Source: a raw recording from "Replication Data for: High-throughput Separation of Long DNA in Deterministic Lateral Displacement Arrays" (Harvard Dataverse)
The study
The authors drive purified, dye-stained DNA of different lengths by pressure through PDMS micropillar arrays (deterministic lateral displacement, a size-sorting principle) and measure its position across the channel at inlet and outlet, varying flow speed, concentration and device. There are no cells or enzymes; transport is passive.

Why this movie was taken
It is one of a pressure series on a mixture of phage T4 DNA (166 kbp, 8 µg/mL) and phage lambda DNA (48.5 kbp, 24 µg/mL), collected to obtain each DNA's lateral distribution. Grey is widefield Cy5-filter fluorescence from YOYO-3-stained lambda DNA; T4 was filmed in a separate recording. Pillars are unstained. Sample enters along one side beside DNA-free buffer. The view is the outlet region at 100 mbar, mean gap speed about 640 µm/s; flow is inferred to run bottom to top. Pillar pitch is about 18 µm, gaps 2.8 µm, row shift 1/50. 10x, 1.6 µm/pixel; 148 raw frames, 101.7 ms apart, 0 to 14.96 s, exposure 100 ms. When flow started is unknown. DNA moves more than half a pitch per frame, so it is motion-blurred and apparent pattern motion may be aliased; single molecules are not followed. Light smoothing, fixed contrast, gamma 0.7.

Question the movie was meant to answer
Where across the array does the lambda DNA lie at the outlet at this pressure, and does its distribution change during the recording?

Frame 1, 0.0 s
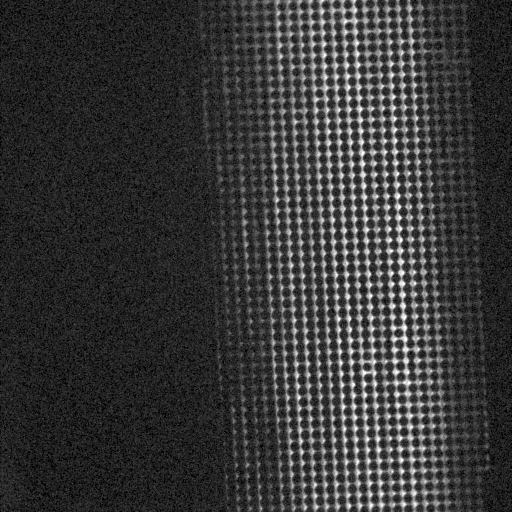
Purified phage lambda DNA is being carried passively through a pillar array. In solution, each 48.5-kbp molecule is a soft random coil about a micrometre across, constantly reshaped by thermal motion. Deterministic lateral displacement sorts by size because each row is slightly offset: small objects follow the flow lines and zigzag around pillars, while objects above a critical size are bumped sideways at each row. DNA complicates this rule, since shear can stretch coils and crowded coils can interact. The experiment asks where lambda leaves the array at 100 mbar, and whether that position is steady. T4 shares the sample but is not visible here.

Lambda is already flowing at the outlet, so the recording starts after filling. YOYO-3 signal forms a band roughly 25 pillar columns wide, with a dense core and sparser shoulders; one sparse shoulder ends abruptly along the last pillar column, probably at the channel side wall. A companion recording of T4 shows the array to be about 30 columns wide, so only some six columns on the buffer side carry little detectable lambda; the wider dark area beyond them lies outside the array. DNA fills the gaps as lanes between dark, unstained pillars. Because molecules cross several pillars per exposure, these lanes show time-averaged occupancy, not individual coils. Brighter outlines around a few core pillars may be DNA held there, but one frame cannot establish this, nor distinguish bumping from zigzagging.

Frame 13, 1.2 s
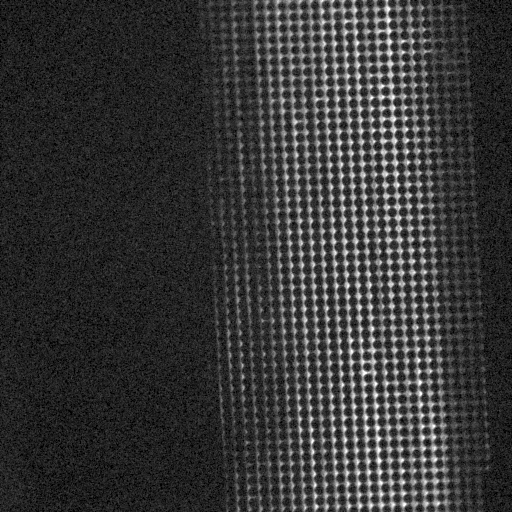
The lambda stream keeps its overall place at the outlet, but its internal distribution is not fixed. Near the downstream end, the lanes at the dense core's buffer-side edge have gained about a quarter more DNA, moving that edge outward by about half a pillar column, while farther upstream it has drawn back by about one. In the sparse shoulder, upstream lanes have become sharper, and this lane-rich stretch seems to extend progressively downstream. That fits concentration differences carried along by the flow.

Diffusion across whole columns would be too slow for this, so local flow or the incoming DNA concentration probably varies. At gap shear rates of hundreds per second, lambda coils should stretch faster than they relax; in other work, lambda at 400 µg/mL makes flow through pillar arrays elastic and unsteady [PMC10603618], but this sample is more than ten times more dilute, so that comparison is weak. An uneven supply from upstream could do the same.

The bright outlines at a few core pillars persist while DNA flows past, which fits DNA held there, although defective pillars remain possible.

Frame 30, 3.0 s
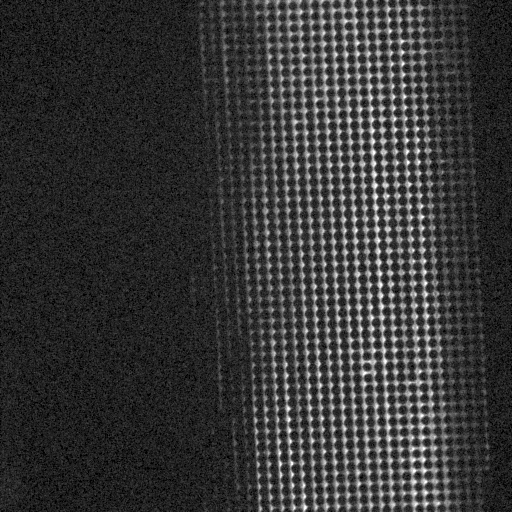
The lambda stream still fluctuates about a stable overall path: upstream, the dense core has now advanced two to three pillar columns toward the buffer. The new step in its edge appears near the upstream end at about 2.2 s and works downstream toward mid-view by 3.0 s. At the downstream end, the core edge has instead drawn back by about half a column, as the upstream edge had at 1.2 s. This sequence supports a pattern carried with the inferred flow. The pattern in these lanes advances at roughly 590 µm/s, close to the mean gap speed, as advection would give, though a travelling flow disturbance could look similar.

Upstream, the inner shoulder lanes have filled while the outer ones have dimmed, which suggests that DNA is being rerouted between lanes, not simply supplied in greater amount. Elastic stress from stretched DNA could drive this, but uneven delivery from upstream remains possible. The sparse shoulder on the opposite side barely changes, so the fluctuation is concentrated toward the buffer. The bright pillar outlines persist in place.

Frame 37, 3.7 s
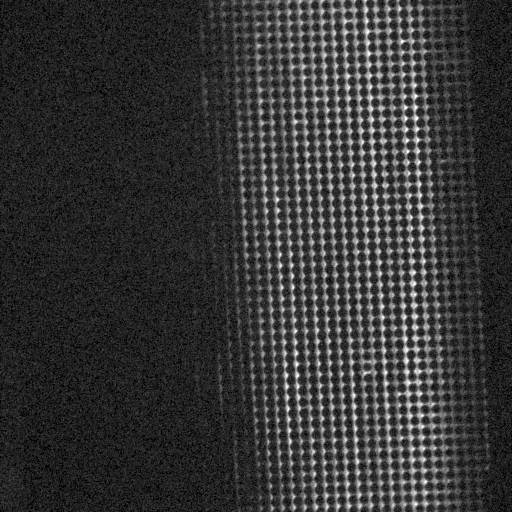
The fluctuation in the lambda stream has been carried on toward the outlet end. The widened stretch of the dense core, whose leading step was nearing mid-view at 3.0 s, now extends well into the downstream half. There, inner shoulder lanes have filled with DNA while several outer lanes have thinned. Behind it, the core edge at the upstream end has drawn back by one to two pillar columns, so the widening behaves as a passing pulse, not a lasting displacement. The pulse keeps a pace of roughly 590 µm/s, a little below the mean gap speed. That fits DNA carried by the flow, averaged over the narrow gaps and the wider spaces between rows.

DNA-rich lanes inside the core also extend farther downstream, so incoming concentration probably varies as well; elastic rerouting remains possible. The far shoulder stays nearly steady, and the fixed pillar outlines persist as DNA passes.

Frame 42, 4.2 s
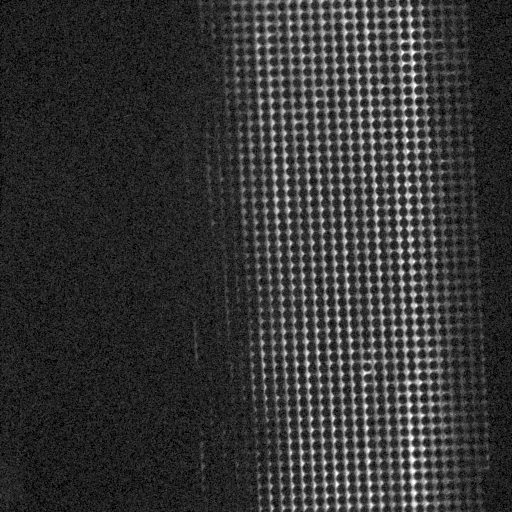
An isolated piece of lambda DNA, a single molecule or a small tangle, is now swept through the buffer-side fringe, and it gives a direct clock for transport. It enters upstream, about six columns outside the dense core, and its motion-blurred tracks join nearly end to end, advancing roughly 63 µm per frame. That is about 620 µm/s, close to the mean gap speed, and it supports the inferred flow direction. It stays in one lane for under twenty rows, too short to distinguish bumping from zigzagging with a 50-row shift cycle. A fainter piece follows.

The inner shoulder lanes carry the pulse at a similar pace, about 590 µm/s, so DNA carried by the flow explains the pulse better than a slower disturbance. The widened core reaches the outlet end while the upstream shoulder thins. A lane on the core's opposite side brightens from upstream, so the DNA supply probably varies across the stream.

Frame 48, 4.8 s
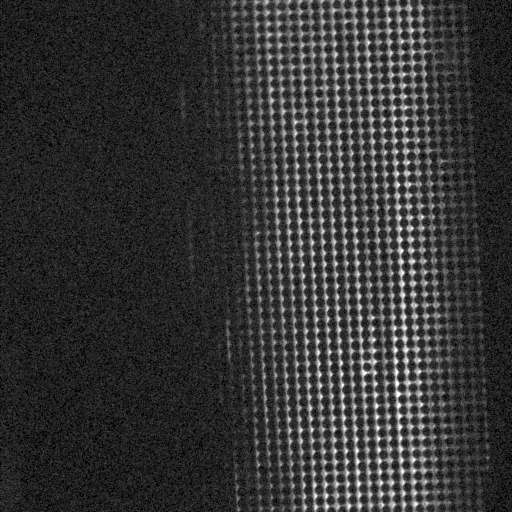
Flow carries the widened pulse of lambda DNA toward the outlet, and a slightly thinner stretch of the stream follows. At the upstream end, the outermost lanes of the dense core have dimmed by up to a tenth, although outlying lanes on the buffer side have brightened. The stream is therefore reshaped lane by lane, not simply shifted sideways.

The isolated DNA piece keeps its pace, crossing about 22 more rows in 0.6 s, or roughly 620 µm/s, which strengthens the advection reading. It stays parallel to the pillar columns, as bumping would produce, but the whole view spans just under 50 rows, so a zigzagging molecule might not switch lanes here either. Another piece enters nearer the core at a similar speed.

On the core's opposite side, the richest lane has moved about one column toward the buffer. Uneven supply or elastic rerouting could both cause this. The far shoulder and the outlined pillar remain in place.

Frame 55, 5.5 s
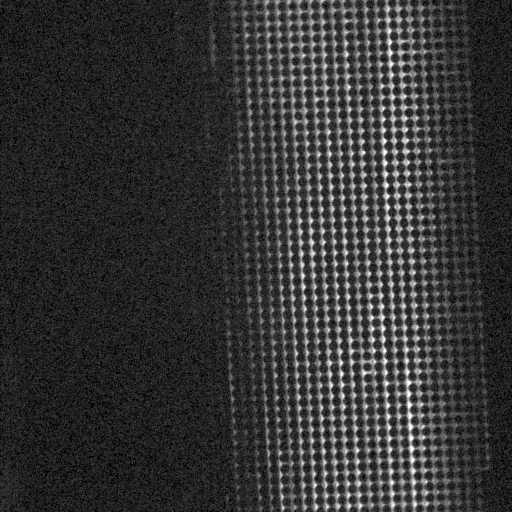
The flow has carried a thinned stretch of the lambda stream into mid-view. There the three lanes at the dense core's buffer-side edge have lost roughly a tenth to a fifth of their DNA, drawing that edge back by about one pillar column. Behind it, at the upstream end, one of these lanes has become richer by about a third while its inner neighbour thins, so the edge is being reshaped lane by lane.

On the core's opposite side, a new DNA-rich lane enters upstream about 0.4 s before this frame and fills downstream. It lies about one column farther from the buffer than the rich lane ahead, so that earlier shift has reversed. DNA-rich lanes on this side advance at only about 450 µm/s, clearly slower than the buffer-side lanes.

The isolated piece nearest the core crosses about 27 rows at roughly 660 µm/s, still parallel to the columns, which is consistent with bumping but not proof.

A coil in the faster lanes passes a pillar every 25–30 ms. Lambda typically needs closer to 100 ms to relax in water, so stretch could accumulate from row to row and feed elastic fluctuations; variable upstream supply remains possible. The outlined pillars persist.

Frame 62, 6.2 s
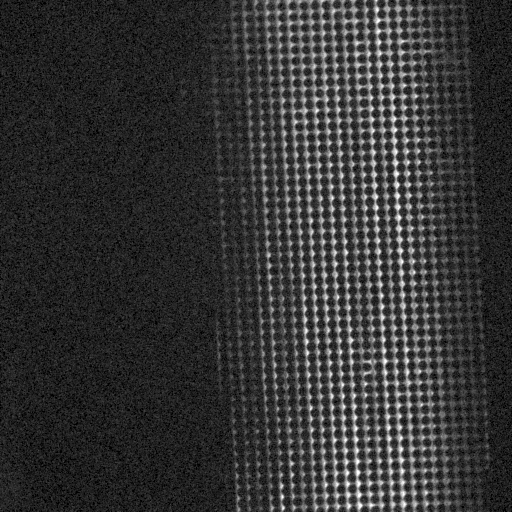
The flow carries the lambda stream's existing pattern through the array almost intact. The thinned stretch has moved from mid-view to the outlet end, where the outer lanes of the dense core lose a tenth to a sixth of their DNA. Behind it, the single enriched edge lane seen upstream at 5.5 s reaches mid-view, still with a thinner neighbour inside it. The DNA-rich lane on the core's opposite side has travelled some 20 rows along the same pillar column in 0.7 s, roughly 450 to 500 µm/s. DNA there therefore seems to move more slowly than the isolated pieces outside the core, perhaps because dissolved DNA thickens the fluid or because the side wall is near.

Because thin and rich lanes keep their order as they pass, most of the unevenness was probably created before the DNA entered this view. That disfavours purely local rerouting, but cannot separate variable sample delivery from elastic fluctuations farther up the array. New variation keeps arriving: at the upstream end the richest lane now lies about five columns nearer the buffer, and an outlying buffer-side lane has brightened. The far shoulder stays steady and the outlined pillars persist.

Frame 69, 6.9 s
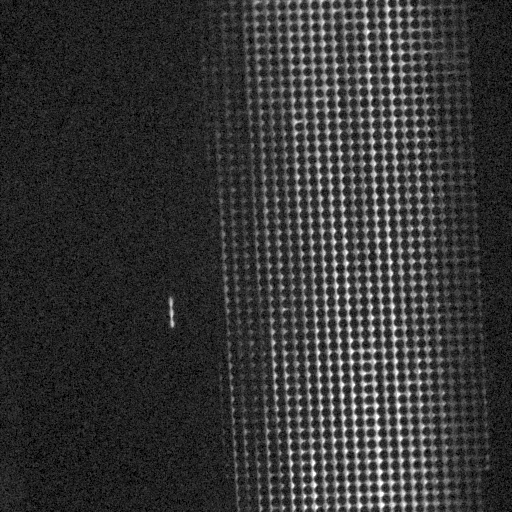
An unusually bright piece of DNA now crosses the DNA-poor strip about five pillar columns outside the lambda stream. It enters upstream at about 6.3 s and covers some 58 µm per frame, roughly 570 µm/s, parallel to the columns. Its streak is about that long, so blur accounts for most of the length and the object is compact. It is probably a tangle of several molecules, perhaps lambda joined through its cohesive ends, though T4 signal leaking into this filter is possible. Its lane is only about the second from the array's buffer-side edge, which is where a larger object bumped consistently on its way here would end up, but its earlier path is unseen.

Within the stream, another widened stretch arrives: in the upstream third, the core's buffer-side edge has advanced about two columns, behind a sharp step. The outlying lane noted upstream at 6.2 s now reaches past mid-view, at about 590 µm/s. The outlined pillar begins to lose contrast. The far shoulder stays steady, so mainly the buffer side and core keep fluctuating.

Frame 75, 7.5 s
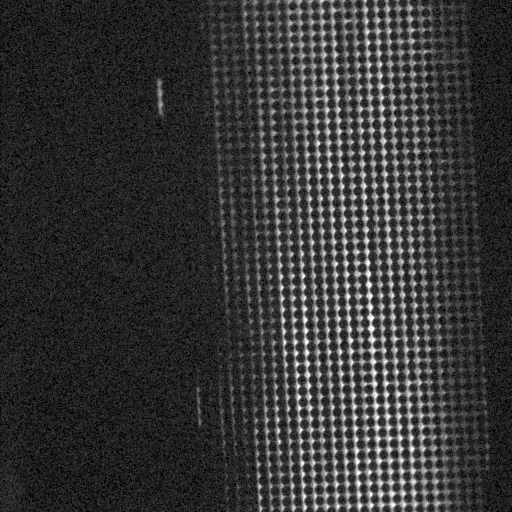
The flow carries the uneven lambda stream downstream. The widened stretch seen in the upstream third at 6.9 s has reached mid-view, its leading edge about 14 rows on in the same pillar columns, while the thinner stretch ahead of it still fills the outlet half. Behind it, a further step upstream moves the core edge about one more column toward the buffer as the outlying lane there fades. Repeated pulses arriving ready-formed suggest that they originate farther up the array, through variable delivery or elastic fluctuations.

One core pillar loses its bright outline between about 7.0 and 7.5 s, as a DNA-rich stretch passes in the neighbouring lane. That weakens the idea of DNA simply stuck there: the outline seems to depend on local flow, as leakage through an uneven gap might, or on loosely held DNA that can be displaced.

The bright DNA piece stays in its lane at about 570 µm/s. A fainter piece, entering at about 7.3 s two columns nearer the stream, moves faster, at about 660 µm/s. The brighter piece may be larger and travel closer to pillars or the channel floor or roof, where flow is slower, but two objects cannot show that.

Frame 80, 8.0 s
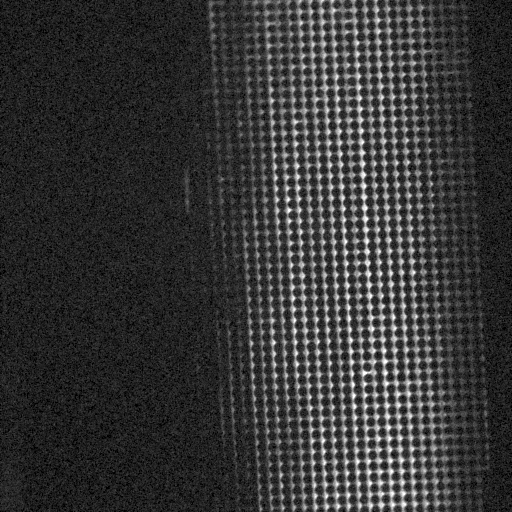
The lambda stream's latest widening is swept through most of the view. Its leading step, at mid-view at 7.5 s, has now reached the outlet quarter, and from there back past mid-view the core's buffer-side edge sits two or three pillar columns farther out than in the thin stretch still ahead. The pattern in these lanes advances at about 550 µm/s and keeps to the same columns. Upstream, the outermost lane stays DNA-rich while several lanes just inside it thin, so the stream again varies lane by lane.

The bright DNA piece leaves at about 7.8 s, still near 570 µm/s, while the fainter one keeps its lane for 20 rows at about 670 µm/s. Both travel outside the crowded stream, so their different speeds say little about how quickly steps within it should smear.

The bright outline around the core pillar has returned in the same place, after fading for most of a second. DNA permanently stuck to the pillar should not vanish and come back like this, so an uneven gap that lets DNA cross between lanes, or an intermittently held strand, explains it better. The far shoulder stays steady.

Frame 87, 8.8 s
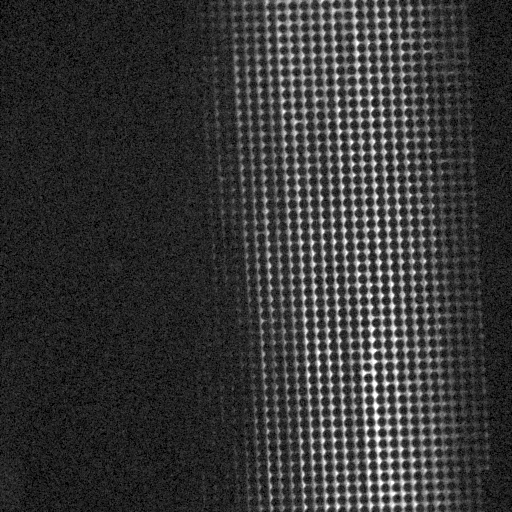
The flow sweeps the lambda stream's widened stretch to the outlet end, and a narrower, more centrally concentrated stretch replaces it upstream. In the upstream half, the dense core's buffer-side edge has retreated by two to three pillar columns; the lanes given up have dimmed by about a third but not emptied. From about 8.4 s, a lane near the core's middle becomes DNA-rich upstream and by 8.8 s lengthens toward mid-view. Thinning outer lanes beside a richer centre would fit rerouting of DNA farther up the array, perhaps by elastic stress, though uneven delivery could produce the same pattern.

The two outlying buffer-side lanes pass as a finite packet: they lay upstream at 8.0 s, move downstream at roughly 500 to 600 µm/s, and leave that fringe nearly dark. The fainter DNA piece exits at about 8.5 s at some 660 µm/s, still in its lane. The far shoulder and outlined pillars remain in place.

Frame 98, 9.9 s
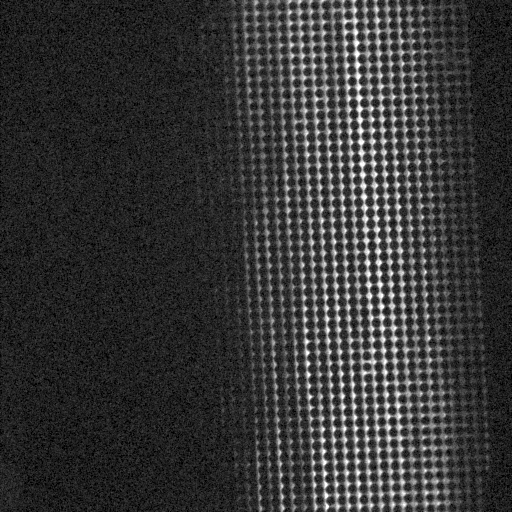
The flow carries the narrow, centre-rich stretch of the lambda stream to the outlet end. The DNA-rich stretch of lane that lay upstream at 8.8 s has moved about 30 rows, at roughly 420 to 480 µm/s, staying within about one pillar column. Around it, the outer buffer-side lanes dim downstream too. Upstream, DNA spreads more evenly over the core's lanes, ending abruptly toward the buffer, with four or five dimmer lanes outside that step.

Diffusion should move a lambda coil only about a micrometre in this time, so lanes one pitch apart exchange little DNA that way. Zigzagging over 30 rows should pass about 60% of a lane's DNA to its neighbour, yet the lane keeps nearly all its contrast, which favours bumping. The usual rule for rigid spheres [PMC7770818] gives a critical diameter near 0.6 µm here, which lambda coils could exceed. The core's lanes again advance more slowly than the buffer-side fringe. The far shoulder and outlined pillars persist.

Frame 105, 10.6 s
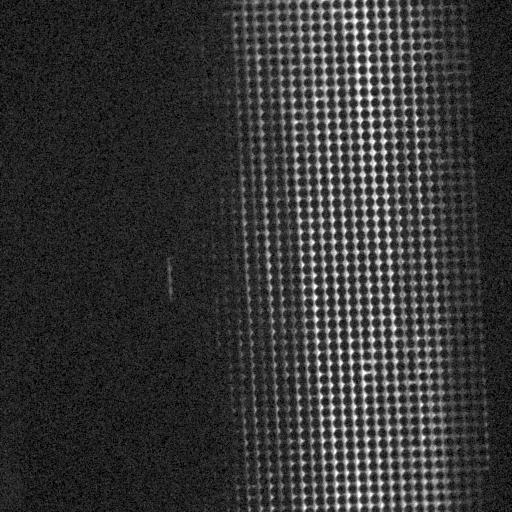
The flow carries the rich central lane toward the outlet, and a more evenly filled lambda core follows through mid-view. On the buffer side, a DNA-rich lane keeps its contrast with the thin lanes between it and the core for about 20 rows. Zigzagging should have passed roughly 40% of its DNA to a neighbour, so this modestly supports bumping. Behind it, upstream, that lane dims by over a third while a lane nearer the core fills, so the core edge itself barely moves. The opposite side of the core also thins around mid-view, so that side varies too.

A new isolated DNA piece enters at about 10.0 s, some 12 columns outside the dense core, in the same lane as the bright piece at 6.9 s, about the second from the array's buffer-side edge. It covers 18 rows at about 640 µm/s, parallel to the columns, and blur explains its streak. It is probably a longer molecule or a small tangle bumped far across, but it looks only half as bright as the earlier piece and moves faster in the same lane, so brightness does not predict sideways displacement; size or depth in the channel could set the speed. The far shoulder and outlined pillar persist.

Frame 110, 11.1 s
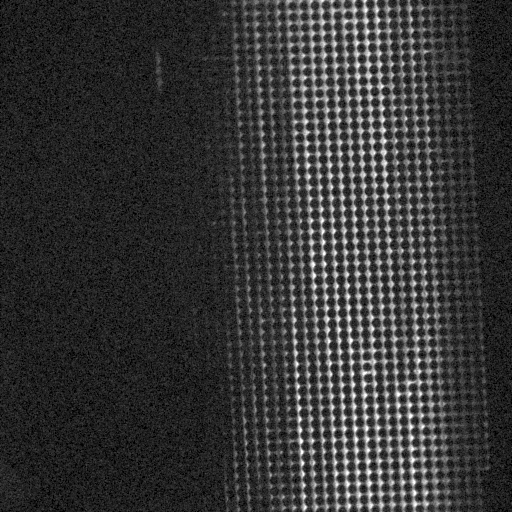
The flow brings another widened stretch of the lambda stream into the upstream half. From about 10.8 s, the dense core's buffer-side edge there lies about one pillar column farther out and ends in a sharp DNA-rich lane, which lengthens downstream to near mid-view by 11.1 s. A narrower stretch runs ahead of it, and the rich central lane fades toward the outlet as it is carried out. On the core's opposite side, another rich lane enters almost simultaneously, so DNA probably increases on both flanks here; that favours varying supply slightly over a simple sideways shift, although elastic effects farther upstream could do it too.

The isolated DNA piece keeps its lane at about 650 µm/s and has now covered nearly 40 rows. A zigzagging molecule would have had roughly a one-in-four chance of not switching, so bumping gains modest support. Its dimming could reflect focus or uneven illumination. The outlined pillars and far shoulder persist.

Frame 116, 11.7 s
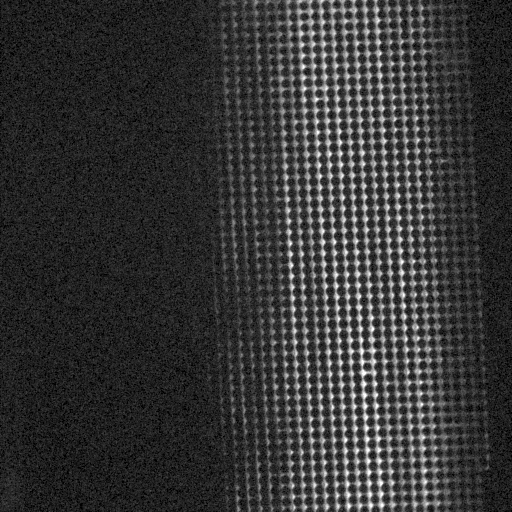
The flow carries the widened lambda stretch into the downstream half without erasing its sharp buffer-side edge. The DNA-rich lane forming that edge advances roughly 15 rows in the same pillar column, at about 450 to 500 µm/s. The rich lane on the opposite flank travels with it at a similar pace, so both features probably formed before entering this view.

Behind them the edge lane dims, and from about 11.5 s two lanes near the core's middle become slightly richer, by about a tenth. They pass beside the outlined pillar but are already rich upstream of it, so DNA shed from the pillar cannot be their source. A lane between them and the opposite flank thins at the same time. Enriched and depleted lanes side by side fit either fluctuating delivery or elastic rerouting farther up the array.

The isolated DNA piece leaves at about 11.3 s, still in its lane after nearly 50 rows. Ideal zigzagging would almost certainly have switched it, so bumping is now well supported for this object, though one object cannot speak for ordinary lambda coils. The far shoulder stays steady.

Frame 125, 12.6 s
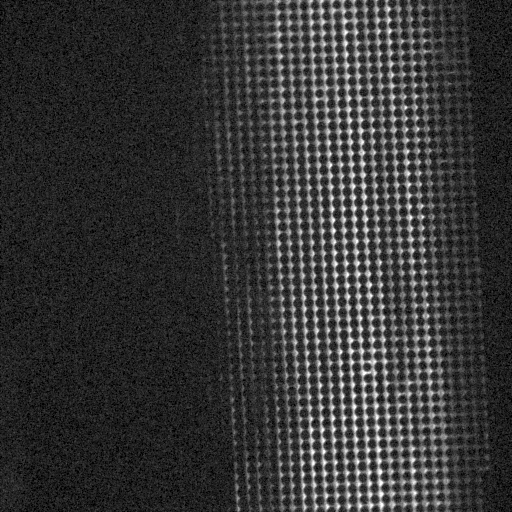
The flow carries the lambda stream's slightly enriched middle lanes through the view, behind a widened stretch that now fills the downstream half. There the dense core's buffer-side edge lies about one pillar column farther out than at 11.7 s. At the upstream end it has hardly moved, with thin outer lanes beyond it. Since about 11.7 s, one or two lanes between the core's middle and its opposite flank have also thinned from upstream, the gap moving downstream at about 450 µm/s, while a flank lane stays rich. DNA is therefore depleted inside the stream as well as varying at its edge, which neither a simple sideways shift nor uniformly weaker supply explains.

A faint isolated piece enters at about 12.0 s, some nine columns outside the core, and covers about 23 rows at roughly 670 µm/s in one lane. Like the faint piece at 7.5 s, it outruns the bright one. Smaller size is possible, but position in the channel depth could affect both speed and brightness. Zigzagging would still have spared it a switch about half the time. The far shoulder and outlined pillar persist.

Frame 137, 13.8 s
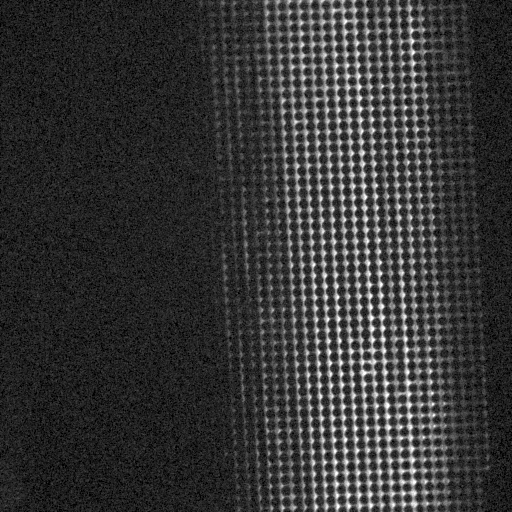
The flow replaces the unevenly depleted part of the lambda stream with a more evenly filled core. The lanes thinned between the core's middle and its opposite flank refill from upstream from about 13.2 s, so their earlier gap was a passing packet and not a lasting obstruction. A narrower stretch now occupies mid-view, its buffer-side edge about one pillar column farther in than at 12.6 s, with a wider stretch ahead of it at the outlet end.

At the upstream end, inner shoulder lanes fill by about two columns from roughly 13.4 s, while the outermost buffer-side lanes fade. This repeats the opposite changes seen at 3.0 s, so a uniformly stronger supply cannot explain it; rerouting farther up the array, or laterally uneven delivery, remains possible.

The faint isolated piece leaves at about 13.1 s, near 650 µm/s and apparently without switching lanes, which modestly favours bumping for that object. The far shoulder and outlined pillar persist.

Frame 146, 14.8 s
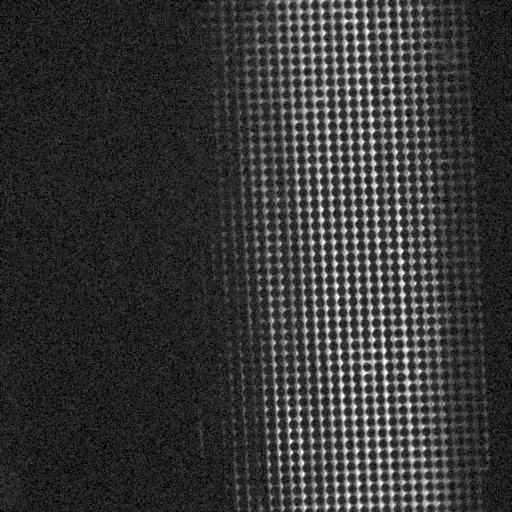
The flow brings one more pulse of lambda DNA into view as the recording ends. The moderately filled inner shoulder that was upstream at 13.8 s now spans mid-view, although the dense core beside it has drawn back by about half a pillar column. From about 14.4 s, the core's upstream buffer-side edge lies about two columns farther out and ends in a sharp, DNA-rich lane. By 14.8 s this reaches roughly 15 rows, consistent with transport at about 500 µm/s. The narrower stretch has moved to the outlet end.

A faint isolated piece enters at about 14.7 s, some seven columns outside the core, moving at roughly 600 µm/s, too briefly to tell bumping from zigzagging.

Across 15 s, enough for eight to ten transits of the view, the band's centre stayed put to within about a quarter of a column, while its buffer side and internal lanes fluctuated repeatedly. The far shoulder stayed steady, and the outlined pillars persisted apart from the brief loss at one of them. Over the whole recording, fluctuations carried some 40 rows stay centred on their starting lanes, whereas zigzagging should have shifted most of their DNA by one column. Lambda in this view therefore mostly follows the pillar columns, as bumping would make it do, unless the local flow itself runs along them. Elastic instability and uneven supply both remain possible.

